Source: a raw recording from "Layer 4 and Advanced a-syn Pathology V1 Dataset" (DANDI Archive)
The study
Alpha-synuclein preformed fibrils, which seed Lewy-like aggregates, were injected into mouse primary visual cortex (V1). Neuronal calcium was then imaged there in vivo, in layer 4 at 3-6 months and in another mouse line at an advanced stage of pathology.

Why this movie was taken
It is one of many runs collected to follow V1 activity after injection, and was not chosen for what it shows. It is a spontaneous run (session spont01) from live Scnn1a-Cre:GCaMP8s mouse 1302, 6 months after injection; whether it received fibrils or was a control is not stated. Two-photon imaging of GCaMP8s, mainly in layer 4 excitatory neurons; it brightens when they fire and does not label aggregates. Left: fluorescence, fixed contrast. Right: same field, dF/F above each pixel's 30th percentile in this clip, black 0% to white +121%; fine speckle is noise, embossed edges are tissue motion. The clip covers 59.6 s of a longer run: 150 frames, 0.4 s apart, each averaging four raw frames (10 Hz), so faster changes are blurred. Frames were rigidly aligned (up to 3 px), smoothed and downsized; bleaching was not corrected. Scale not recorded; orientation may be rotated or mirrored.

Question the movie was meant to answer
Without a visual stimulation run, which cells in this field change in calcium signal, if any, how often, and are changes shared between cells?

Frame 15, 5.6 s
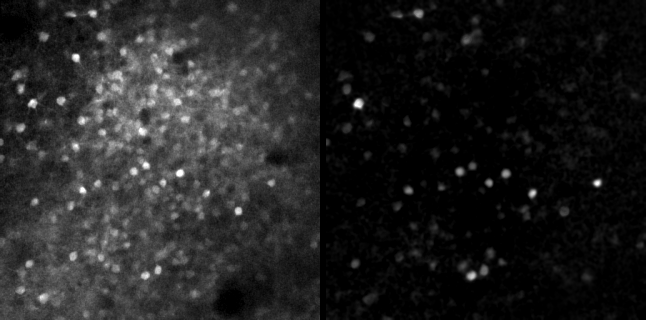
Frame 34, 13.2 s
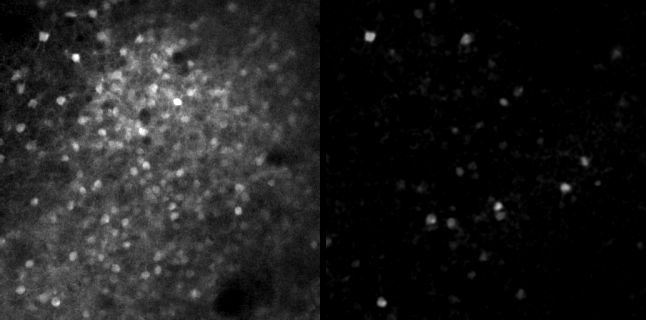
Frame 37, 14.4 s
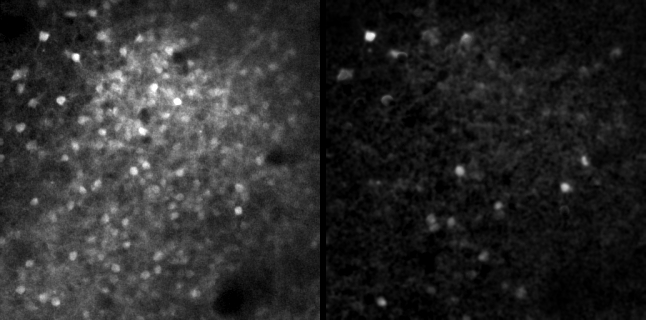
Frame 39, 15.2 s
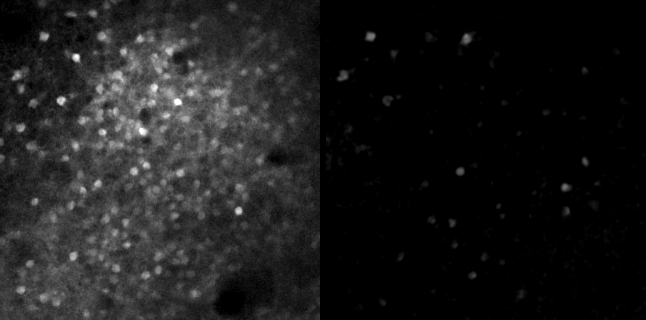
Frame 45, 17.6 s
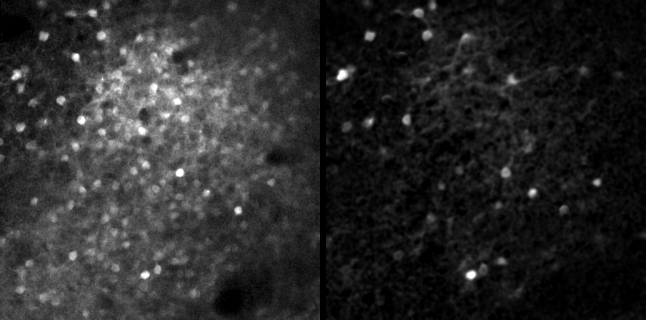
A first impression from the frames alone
The group of neurons active at about 2-7 s appears to reactivate at about 16-22 s. The notes treat these as separate episodes. In the contact sheets, several of the same somata are bright at 3.2-6.8 s and again at 17.6-20.4 s, including two mid-field cells, a more lateral cell and the distant soma. Most are dim at 13.2-13.6 s, when a different set is active. One member is already bright before the mid-field partner jumps in both episodes (1.6 before 2.4-3.2 s; 16.8 before 17.6-18.4 s). A subset, including the mid-field cell and the distant soma, is weakly raised again at 56-59.6 s. Recurring ensembles in spontaneous V1 activity are known from other work. If real here, sharing is about which cells fire together more than exact onset, which a pooled onset-bunching test would miss. Two repeats could be chance among long-bout cells, or the return of the same focal plane.

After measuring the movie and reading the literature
Some resting visual neurons switch on twice
In one minute of activity recorded without a stimulus run, 12 of 143 active visual-cortex neurons were on at about 2-7 s, off at about 13-15 s and on again at about 17-22 s, but two bouts in one clip, with windows picked by eye and partly shared membership, do not show that these cells form a recurring group.

First, what went against an ensemble, and what could not be run. The windows were picked by eye. When all placements are searched, the return does not exceed shuffles that keep each cell's slow timing (p 0.146), and none of five other movies shows an excess. Another pair of windows is more alike than this one. Within the first 32 s, overall similarity is at chance. The remaining 240 s of the run, an axial reference and behaviour records were unavailable.

What is seen is simpler. Five named cells are bright at 2-7 s, low at about 13-15 s and bright again at 16-22 s after neuropil subtraction. Counted across the field, 12 of 143 active cells go on, off and on at a 0.3 dF/F threshold. At those fixed windows this exceeds chance (5.8 expected, p 0.0045), but at a 0.4 threshold it does not (6 cells, p 0.16). Eight cells join only the first bout and five only the second.

Much of the field dims together in the gap. Removing the active cells' common signal takes the count to chance (4, p 0.65), though it may also remove a real ensemble. Removing a background signal that excludes those cells leaves an excess (13 rebounds against 7.1, p 0.009). A shared slow state therefore explains part of the return; the cause itself is untested.

Focus is an unlikely explanation. Lateral position differs by 0.06 px between bouts, vessel shadows are stable and steady cells' shapes do not revert. In 11 of 39 near pairs the two cells change in opposite directions. Small axial shifts remain possible.

Could processing have made this? Four-frame averaging blurs onsets to 0.4 s but cannot create bouts of several seconds. Clipping flattens three of the 12 cells, including one named mid-field cell, and exaggerates how equal its plateaus look. Excerpting matters most: the clip starts inside the first bout and limits the evidence to two full events.

The claimed order fails: the distant soma is last of the five in the first bout and first in the second. At 56-59.6 s, 7 of 14 cells active in both bouts are raised again, more than activity-matched cells (p 0.0002), but the population pattern does not return.

My reading is slow bouts in a favoured set of cells under a partly shared state (about 55%), with a specific ensemble possible (about 30%). Recurring ensembles in visual cortex are well described in layer 2/3 (PMC8376248). Only the mainly layer 4 setting differs. Injection status is not recorded, so nothing here bears on alpha-synuclein.

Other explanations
1) Specific recurring ensemble beyond shared state: about 30%. For: rebounds survive background removal (p 0.009), partial r 0.46, stratified p 0.047, subset raised again at the end (7 of 14, p 0.0002). Against: two full events, no stable order, 8 A-only and 5 B-only cells, and failure in the window search against jitter (p 0.146), against the maximum pair similarity (0.38 vs 0.46), within-32 s correlation (p 0.50 and 0.987) and active-mean regression (p 0.65).
2) Return of the same focal plane: about 10%. For: fine texture away from active cells mirrors the population similarity (r 0.87-0.89); variable-cell shapes correlate between A and B (0.34), though brightness alters those shapes; some slow change at 44-52 s appears in steady-cell shapes too (-0.31, -0.33). Against: texture match is 0.71-0.87 in all five other movies, so it probably includes neuropil activity; lateral shifts between windows are at most 0.12 px RMS, A-B 0.06; vessel depth 0.399, 0.410, 0.413 in A, gap, B; 238 steady cells' shapes barely match A to B (0.09); 11 of 39 near pairs change in opposite directions from A to gap. No z-stack exists, so small axial shifts are not excluded.
3) Neuropil spill: about 1%. Similarity is 0.37-0.38 at subtraction factors 0, 0.7, 1.0.
4) Unlogged light or sound: about 4%, untestable.

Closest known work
PMC8376248 (opened), nearest: recurring ensembles in spontaneous and evoked activity of awake mouse visual cortex, tested with circular-shift surrogates and followed for weeks. Same: area, two-photon imaging, groups that return without a changing stimulus. Differs: layer 2/3, GCaMP6, many events. Left as new: only the mainly layer 4 population and one two-bout example, not shown to be an ensemble.
PMC8643497 (opened): striatal fibril seeding raised spontaneous activity and whisking-associated correlation in layer 2/3 of somatosensory cortex, with no correlation difference during stationary epochs. Differs: area, layer, injection; our mouse's injection is unknown, and the passages read do not report group recurrence.
PMC8853659 (abstract only): arousal affects population activity diversely, compatible with a slow shared state.
PMC4338011 (abstract only): correlations in spontaneous V1 activity rise under isoflurane.

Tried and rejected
Sequence replay: best forward match 0.37 (12 s segments at 2.4 and 20.0 s) beat its null, but a reversed match reached 0.33 and high reversed matches occur in other movies; slow persistence, not replay.
Whole-clip circular-shift p values (0.0003-0.001) were not taken as decisive: they ignore the first-half/second-half shift.
Cubic detrending with common-signal removal lowered A-B similarity to 0.19.
Brightness normalisation of every frame gave 8 on-off-on cells at 0.3 (p 0.057) and 12 rebounds (p 0.013).
Block registration failed on a library option and was redone.
Detection check, by eye only: a gratings run, other5, shows a regular checkerboard in the similarity matrix. The on-off-on counter was not shown to detect a planted repeat; it found no excess in that run (p 0.91).
Texture similarity was dropped as a focus measure because it also follows activity.

